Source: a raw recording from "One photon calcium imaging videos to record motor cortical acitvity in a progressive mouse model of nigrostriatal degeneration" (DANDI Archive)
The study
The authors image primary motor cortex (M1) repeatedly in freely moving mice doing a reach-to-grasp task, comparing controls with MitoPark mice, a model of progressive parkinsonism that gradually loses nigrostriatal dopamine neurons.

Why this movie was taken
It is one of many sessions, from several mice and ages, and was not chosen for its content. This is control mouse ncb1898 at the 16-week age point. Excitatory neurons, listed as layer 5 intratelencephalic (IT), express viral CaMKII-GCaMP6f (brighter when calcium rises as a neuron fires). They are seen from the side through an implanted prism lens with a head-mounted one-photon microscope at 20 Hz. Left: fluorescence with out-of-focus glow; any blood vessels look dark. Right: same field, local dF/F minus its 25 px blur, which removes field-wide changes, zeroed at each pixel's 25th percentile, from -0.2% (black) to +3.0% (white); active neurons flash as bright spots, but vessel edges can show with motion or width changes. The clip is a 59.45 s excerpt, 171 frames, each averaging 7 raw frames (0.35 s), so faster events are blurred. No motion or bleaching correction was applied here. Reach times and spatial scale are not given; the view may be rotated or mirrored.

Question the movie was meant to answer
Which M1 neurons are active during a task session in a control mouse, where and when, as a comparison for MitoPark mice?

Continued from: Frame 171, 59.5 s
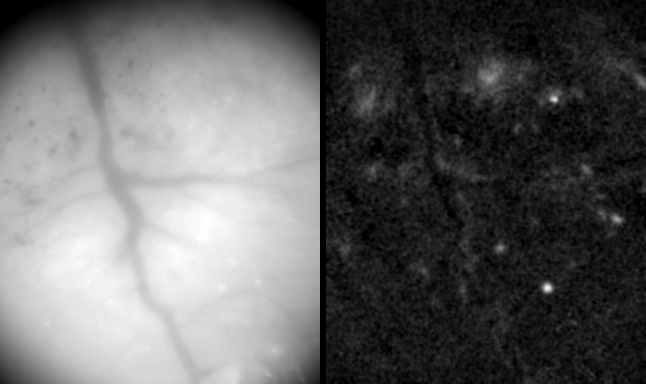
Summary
Excitatory M1 neurons, listed as layer 5 IT cells, integrate cortical and thalamic input. When they spike, calcium enters and brightens GCaMP6f, whose slow decay makes bursts outlast the spikes. Here firing was sparse and handed over among small, overlapping groups: of about 66 sources that flashed clearly, three or four were typically active together and never more than about eight. Bursts typically lasted 1 to 2 s, and about a third of the sources fired more than once. One neuron above the vessel's side branch dominated at 0 to 1.4 s, neighbours joined by 2.1 s, and other cells followed by 5.2 to 9.4 s. A low soma below the side branch fired in episodes from 5 s and stayed active from about 18 to 30 s while other cells changed. Recruitment was broadest at about 29 to 32 s and 35 to 37 s, with a smaller rise at 46 to 49 s; lulls came near 20.6 s, 25 to 26 s, 38.5 to 45 s and 52 to 53 s. Groups started and ended unevenly, so any shared drive met different inputs or thresholds. The excerpt ends with a few active cells and diffuse glow. Rapid reversals of paired vessel edges match whole-field shifts of up to about 1.3 px, so they reflect tissue displacement rather than dilation.

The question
Partly. The movie shows where and when bright bursts occur: above the side branch at 0.0 s, far down on both sides of the trunk at 14.0 s, in the persistent low soma at 26.2 s, midway below the side branch at 41.3 s, and on both sides of the side branch at 59.5 s. It cannot give a complete list of active neurons, because weak or out-of-focus cells are missed, displacement hides or mimics faint ones, and the 25th-percentile baseline mutes cells active most of the time. One small spot beside the trunk shows the risk: it brightened in a single step at 13 to 17 s, then held its level and flickered only with tissue shifts, so it is probably not a bursting cell. Without reach times, activity cannot be tied to the task. One control excerpt also cannot show a difference from MitoPark mice: counted the same way, sources were active about 5% of the time here and in this mouse at 18 weeks, but about 15% in another control, so controls themselves vary.

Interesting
1. One neuron held raised calcium for about 12 s (18 to 30 s) through repeated handovers elsewhere, after episodes at 5 to 9 and 11 to 16 s, then stayed quiet from 33 s. It dipped and rose afresh at 20.3, 24.1 and 27.3 s, so renewed bursts fit better than slow clearance alone. This could reflect posture or a sustained behavioural state. I am confident of the persistence, not the cause. Test by aligning repeated sessions with limb tracking, and by recording spikes or voltage.

2. The same neurons came back: one above the side branch dominated near 6, 15 and 29 s, a near-trunk soma fired near 1.4, 9, 32 and 37 s, and a cell across the upper trunk near 4, 10, 18 and 30.5 s. They did not always return with the same partners, and cells recruited together could fall separately, as after 47 s. Repeated movements or an internal state could call them up. I am confident of the recurrence, not of what drives it. Test with motion-corrected, deconvolved traces aligned to reaches, comparing lagged correlations with shuffled data.

3. Diffuse glow beside the upper trunk appeared near 25 s and again from 28.3 to 31 s, sometimes while nearby somata stayed weak; the glow at 59.5 s lay elsewhere. These could be deeper somata or local neuropil patches with their own input. I am confident that there are at least two sites, but unsure of their source. Test with two-photon imaging or soma-targeted GCaMP.

